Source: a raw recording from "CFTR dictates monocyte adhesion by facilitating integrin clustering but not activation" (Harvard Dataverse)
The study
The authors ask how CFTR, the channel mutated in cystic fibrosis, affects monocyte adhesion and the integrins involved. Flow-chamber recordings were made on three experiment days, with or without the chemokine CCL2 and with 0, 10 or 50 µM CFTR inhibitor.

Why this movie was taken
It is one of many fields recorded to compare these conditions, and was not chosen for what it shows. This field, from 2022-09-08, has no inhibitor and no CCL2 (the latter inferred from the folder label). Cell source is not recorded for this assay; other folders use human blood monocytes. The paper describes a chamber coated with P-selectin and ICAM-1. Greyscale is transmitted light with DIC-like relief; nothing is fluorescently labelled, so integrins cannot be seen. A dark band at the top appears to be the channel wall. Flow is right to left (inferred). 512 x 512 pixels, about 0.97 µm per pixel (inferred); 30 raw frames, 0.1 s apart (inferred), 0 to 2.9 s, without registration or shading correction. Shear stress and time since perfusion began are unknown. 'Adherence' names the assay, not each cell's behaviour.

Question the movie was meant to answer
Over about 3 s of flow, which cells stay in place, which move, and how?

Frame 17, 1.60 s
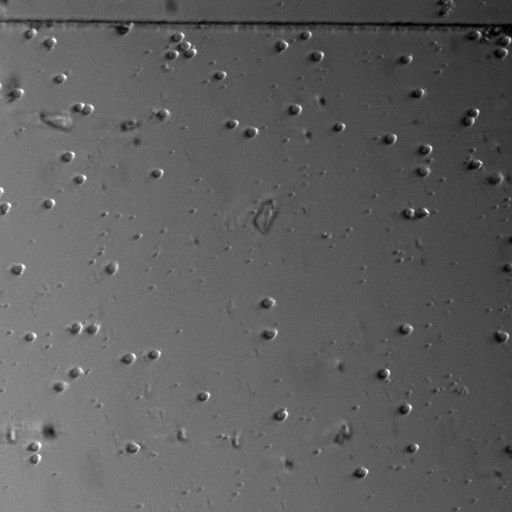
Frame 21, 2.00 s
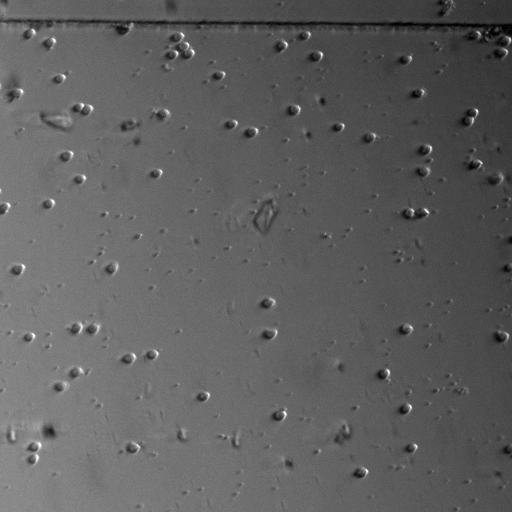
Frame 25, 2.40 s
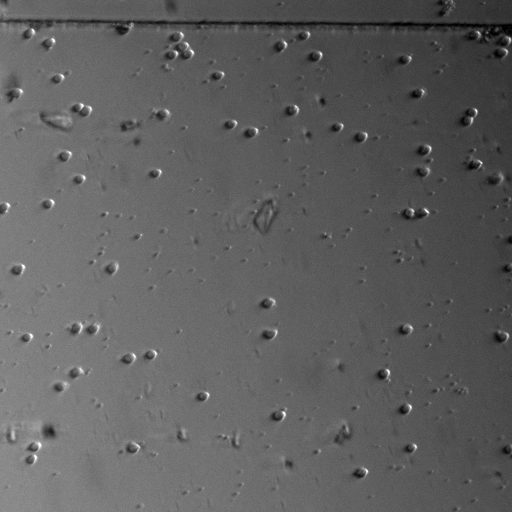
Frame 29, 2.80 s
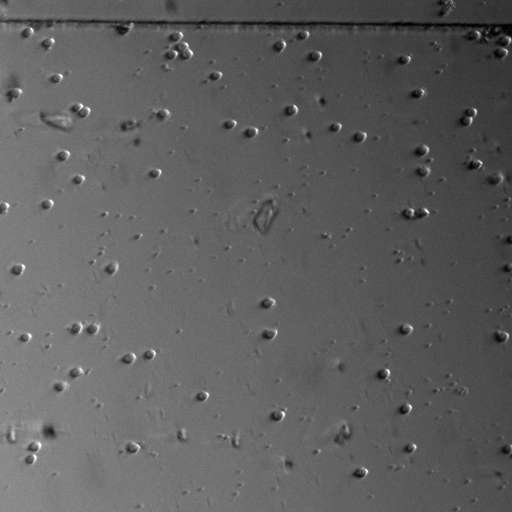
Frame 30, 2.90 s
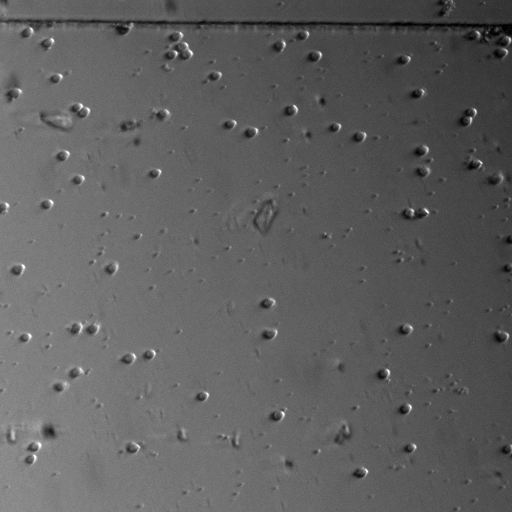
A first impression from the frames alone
A cell jumps about 20 µm and then brakes roughly geometrically, which could be tether extension rather than full release. Seen: after creeping less than 3 µm in 1.9 s, the cell moves nearly 20 µm in one 0.1 s step, then about 4.5, 2, 1 and 0.6 µm in the following steps. Its rear looks drawn out at 2.10 s, although a surface particle overlaps there. Neighbours do not jump. Known: leukocytes can pull membrane tethers from selectin bonds under flow. Inference: the steps halve in a regular way, which fits one surviving bond paying out a lengthening tether as well as it fits release followed by new bonds forming. In the tether case the cell was never free.

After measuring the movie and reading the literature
A monocyte slips 19 µm, then brakes
One white blood cell that had been creeping along a sticky surface suddenly slid about 19 µm in a tenth of a second and slowed to a creep again; smaller jumps occur in four of five sister movies, and the stretched tail that hinted at a membrane thread is explained by motion blur.

What cannot be tested comes first: nothing here is labelled, so what held, released and braked the cell is unknown, and the exposure time is not recorded.

The event is real, in one cell. A monocyte creeps 3.1 µm in 1.9 s, speeds up slightly over its last three steps, then moves 19.2 µm in one 0.1 s frame. It slows by 4.3, 2.25, 1.06, 0.55, 0.38, 0.27 and 0.14 µm per frame and creeps again. The next largest step by any other cell in the movie is 1.8 µm and step noise is about 0.07 µm; there are no repeated frames or stage jumps. The frames are raw, so averaging did not create it, but 10 frames/s hides the path inside the jump.

The drawn-out rear survives removal of the overlapping particle but is blur from the camera's exposure. Shifted sharp images reproduce that frame as well as one sharp frame reproduces the next (4.10 vs 4.26; one sharp copy 6.73). Stretching of the rear alone would leave the front sharp; instead blur fitted on the rear alone predicts the front (rms 4.98, against 6.27 for the best sharp copy), and the reverse holds (5.88 vs 8.65). The margin shrinks with a later template (6.58 vs 6.88), so some added deformation remains possible.

The halving is real from frame 21 on (tau 0.136 s), but the curve would need 0.165 s to come from the start site, so a faster transit came first. Blur analysis hints at a brief halt in frame 21 and a second slip. That hint depends on the exposure, and a test over 29 events failed to fix it. Near-constant halving appears in 2 of 24 jumps, this one included. This is weak evidence against a tether law, because smaller jumps fall to creep speed within two or three frames and no other jump is this large; the median ratios (0.34, 0.52, 0.67, 0.77) do show general braking.

Smaller jumps occur in 4 of 5 other movies (28 events, 15 of them in one; none in the CCL2 field). One field per condition supports no comparison.

The best reading is an attachment failing, a short slip and recapture, at 0.55. One tether paying out throughout (0.2), or a tether braking only the tail (0.2), stay open. The nearest paper opened, PMC4928115, shows such jumps when neutrophil tethers break on P-selectin. What is left as new is one long monocyte slip with its braking followed. The source paper could not be opened; its record reports nothing of this kind.

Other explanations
(1) First reader's version: one surviving bond pays out a tether from the original site throughout, the cell never free; about 0.2. For: exponential tail as for a Kelvin-Voigt element under constant load, distance within the reported 20 µm tether length, about 2 px sideways shift. Against: one relaxation does not cover the jump, no thread, the rear is blurred together with the front. A non-exponential tether law is not excluded.
(2) Mixed: one attachment breaks and an existing or new tether goes taut, so only the last few µm are tether braking; about 0.2. For: fast phase then exponential tail; tether-break jumps are known. Against: no tether seen. Not separable from the best explanation at 10 frames/s.
(3) Caught by the surface particle at x 372-380; about 0.04. For: the rear rim meets it in frame 21. Against: the cell passed over it and kept slowing beyond it.
(4) Tracking, drift or frame artefact for the jump; under 0.01.

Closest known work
Nearest: PMC4928115 (opened, passages): mouse neutrophils on P-selectin at 6-10 dyn/cm2; breaking a membrane-dyed tether makes the cell jump, several breaks within about 0.5 s make a very large jump, tethers 2-30 µm. Same: sudden forward jump then slowing on P-selectin. Differs: tethers seen, other cell type, next displacement only 1.7-fold smaller, no braking law. Left as new here: one monocyte slip of 19 µm with its braking followed frame by frame; no new mechanism.
PMC8230032 (opened, passages): review; tether-break jumps about 2 µm, tethers up to 20 µm, Kelvin-Voigt extension before crossover. No 19 µm jump in the passages read.
PMC3656870 (opened, passages): THP-1 cells by AFM, long viscous tethers via alpha4beta1/VCAM-1; no flow, other ligand.
PMC4474963 (opened, passages): simulated P-selectin tethering.
PMC13685610 (opened, passages): no jumps.
PMC2747329 (tether model) not available.

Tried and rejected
Particle overlap as the cause of the drawn-out rear: rejected. Rear-only stretching: not supported, the front is smeared too; some added deformation is not excluded, since the rear-to-front prediction gain is small with template 25 (6.58 vs 6.88). One exponential for jump plus braking: rejected. Speck at x about 388 as tether anchor: it lies under the cell in frames 1-20, so untestable. A 32 µm "jump" in the inhibitor movie was a false link on debris and is not counted. Deconvolution weight at the transit position in frame 21 (0.10) is not evidence by itself, since control frames 16-20 give 0.11 far from the cell through template mismatch. Exposure time from all events: inconclusive. Smears in other movies are not universal: of seven fast frames fitted, four are clearly smeared or double (other8 frames 2, 16, 21; other2 frame 11) and three are mostly sharp (other2 frame 12, other3 frame 5, other4 frame 18). Free-flow speed from faint streaks: not obtained. Condition effects: one field each, not claimed.

